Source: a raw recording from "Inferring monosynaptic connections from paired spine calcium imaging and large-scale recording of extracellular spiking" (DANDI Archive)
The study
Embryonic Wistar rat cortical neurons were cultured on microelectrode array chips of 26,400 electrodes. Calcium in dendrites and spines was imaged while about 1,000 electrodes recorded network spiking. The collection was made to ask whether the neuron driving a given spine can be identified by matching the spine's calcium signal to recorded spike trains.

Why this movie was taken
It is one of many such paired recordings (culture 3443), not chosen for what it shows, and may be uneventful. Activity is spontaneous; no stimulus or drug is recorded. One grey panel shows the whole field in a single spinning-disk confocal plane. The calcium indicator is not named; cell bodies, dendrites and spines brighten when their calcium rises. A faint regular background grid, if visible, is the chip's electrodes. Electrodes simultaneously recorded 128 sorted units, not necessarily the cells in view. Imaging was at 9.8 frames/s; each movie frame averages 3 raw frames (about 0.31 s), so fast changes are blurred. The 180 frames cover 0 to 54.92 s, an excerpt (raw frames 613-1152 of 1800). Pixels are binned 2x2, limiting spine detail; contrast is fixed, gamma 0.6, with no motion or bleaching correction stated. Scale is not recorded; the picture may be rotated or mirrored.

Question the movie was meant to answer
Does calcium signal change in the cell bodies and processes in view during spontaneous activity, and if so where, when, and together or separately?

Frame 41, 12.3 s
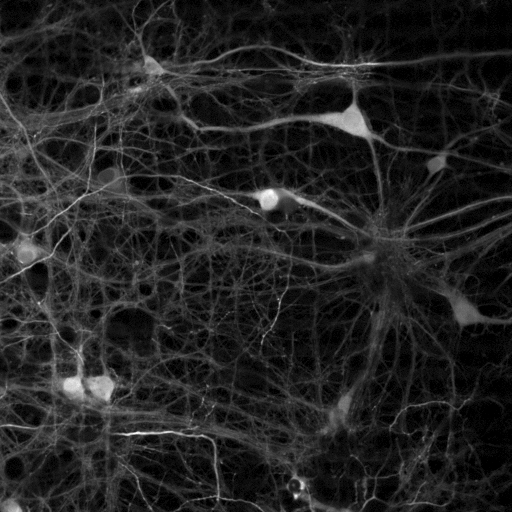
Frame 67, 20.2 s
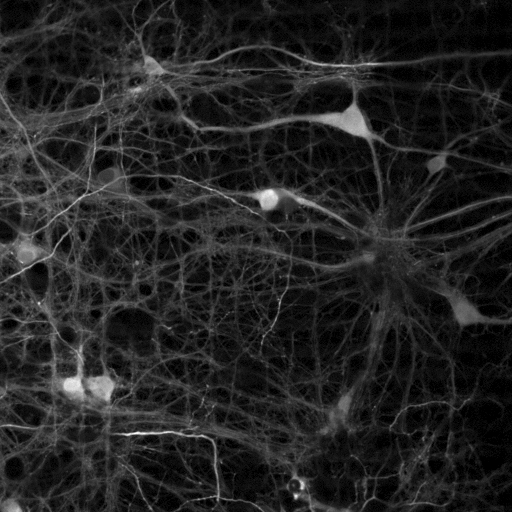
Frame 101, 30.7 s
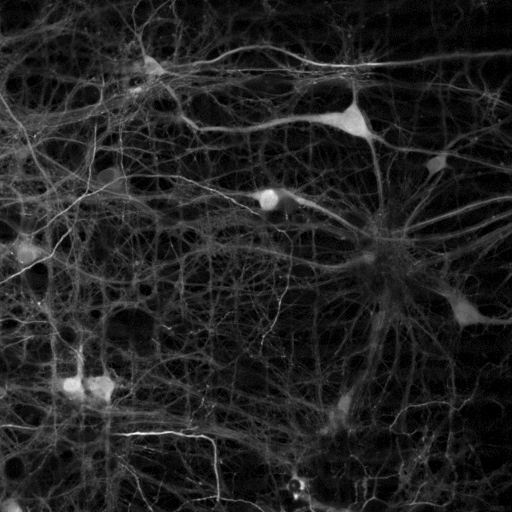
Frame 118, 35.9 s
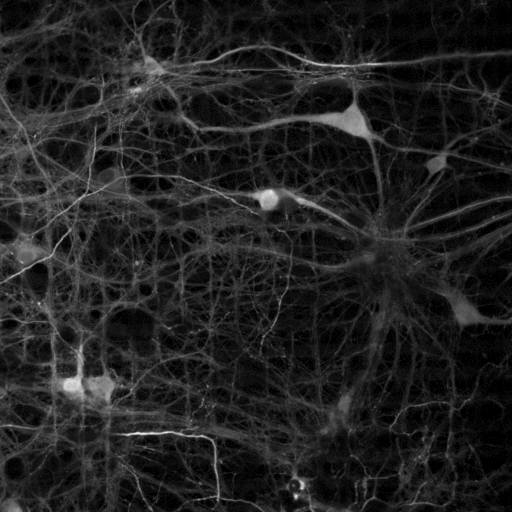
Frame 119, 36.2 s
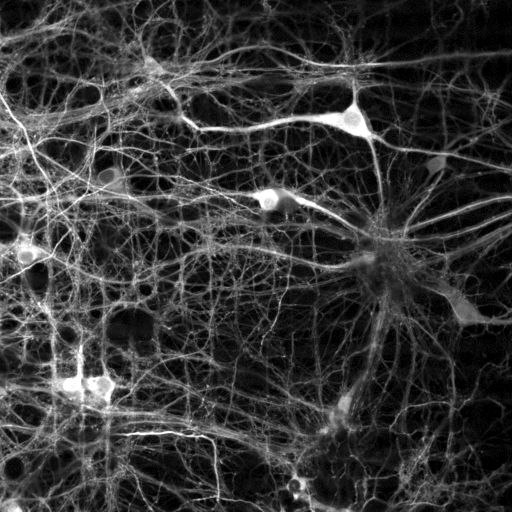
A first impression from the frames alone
One neuron fires apart from the network, and before some of its bursts. Frames: this soma and arbor brighten while the touching partner and most of the mesh stay low or fall (8.0, 12.9, 22.7, 28.8 and 35.6 s), and in the frame just before several bursts (for example 19.0, 40.2 and 54.0 s). The notes count a lead before 7 of 26 bursts against 8 of 90 other quiet frames, with a threshold chosen afterwards. Other bursts (38.4, 42.3 s) have no clear solo lead. Established: consistently early-firing neurons are known in cultured cortical networks. Inference: the cell may be intrinsically active, better driven, or simply the first to recover; a common unseen driver is also possible. Its neighbour's silence shows that closeness alone does not set recruitment.

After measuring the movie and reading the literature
One neuron often fires alone between network bursts
In a rat cortical culture that flashes with calcium about every two seconds, one of five measured neurons lights up with its branches in about half of the gaps between shared bursts while its touching neighbour stays dark, mostly late in the gap; the recording does not show that it triggers the next burst.

Three tests the first reading needs could not be run: raw-rate imaging, matching to a sorted unit, and stimulating the cell. The one available test of a lead came out negative but weak. So cause and true order are untested.

What is seen is plain. This culture brightens as a whole about every two seconds. In 14 of 26 gaps one neuron, the left of a touching pair, brightens with its arbor. At 8.0 s its dendrite climbs from 1429 to 1761 while its partner falls from 2018 to 1674. In 15 of 15 listed frames the partner falls and the mesh, with this arbor removed, does not rise by more than 0.4%. Of five somata measured by one rule, only this one qualifies. Confocal single-plane imaging cannot mix the two cells this cleanly, and binning or gamma cannot invent an arbor. Averaging three raw frames does blur order, which is why the lead cannot be settled; and this is a 55 s excerpt of about 184 s.

It is not always alone: a round cell joins clearly in 2 of 15 events, and slightly on average (p=0.003, uncorrected).

Does it fire before bursts? Raw counts say yes at two of three thresholds (7 of 27 pre-onset frames against 7 of 87), in the same direction in both halves. Compared at equal time since the last burst, the excess is not significant at any of three thresholds, but that comparison would catch a doubled rate only 27% of the time. Gaps with a solo are not shorter, and within graded burst onsets the cell is ahead of the mesh in only 5 of 15. Nine of 15 solo windows already reach the electrode burst time; six end before it.

Solos come late: 12 of 14 by a fixed rule at least 1.5 s after onset. Part of this is bias, because the decaying signal hides early events; without the rule that causes it the clustering remains, weaker (12 of 17, p=0.005). Early recovery of excitability is the best account, by inference. A pacemaker or hidden input is not excluded.

Two of five cells in the sister movie of this culture behave alike; 12 somata in four other cultures do not, with imperfect sensitivity. I claim it for these three cell observations in one culture only.

Nearest known work is PMC11555060, with post-burst recovery and leader neurons in the same kind of culture. What remains new is only an imaged example. The record does not mention it and its paper was not found.

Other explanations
1. A drives or leads bursts (about 0.12). For: raw excess at two of three thresholds, same direction in both halves. Against: latency-matched test negative at 3 of 3 thresholds (weak power), intervals unchanged (14 v 12), A ahead in only 5 of 15 graded onsets.
2. Shared unseen input to A and C (about 0.3 as a contributor, compatible with the main one). For: A-C co-activation p=0.003 uncorrected. Against: C clearly up in only 2 of 15.
3. A excites C directly. A's process reaches C's left dendrite; 0.31 s frames cannot give order. Untested.
4. Intrinsic pacemaking in A (about 0.15). Inseparable from recovery without synaptic block. Untested.
5. Bleed-through, focus, clipping (under 0.02): B and mesh fall while A's arbor rises, 15 of 15.
6. Burst onset split over two frames: possible for the 9 of 15 solos whose window reaches the electrode burst time. It cannot explain the other 6.

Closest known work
Nearest, PMC11555060 (passages opened): rat cortical culture on HD-MEA with single-neuron optogenetics. Same: neurons' responses change after a network burst then recover continuously; leader neurons exist (4 of 290 sites). Differs: electrical and stimulated, causal. Left as new here: only the imaged arbor of one spontaneously solo-firing cell, with its silent touching partner.
PMC3704672 (opened): burst leaders fire consistently first; A does not.
PMC4673430 (passages opened): burst predictors in a 50 ms pre-burst window; our frame is 0.31 s.
PMC5808224 (passages opened): model of adaptation and recovery between bursts; theory only.
PMC1857824 (passages opened): regular, Poisson or bursting single-neuron firing in hippocampal cultures.
PMC13733853 (preprint, passages opened): recovery-dependent bursting in rabbit cortex.
PMC3704913 (search result only): bursts emerging from noise in cultures.

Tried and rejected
- Soma trace as main readout: clipped.
- Innovation over all non-rising frames: flagged second frames of bursts in every cell.
- C's left dendrite: r=0.79 with A because A's process runs there; right dendrite and soma used.
- Whole mesh as silent control: contains A's arbor; masked mesh used.
- My earlier timing figure (14 of 15, no shuffle as extreme): hand-made list and biased detection; replaced by a check.
- Solos shortening the interval: no difference.
- A fixed 0.06 rise rule finds no C solos, so C's share rests on the averaged test and two frames.

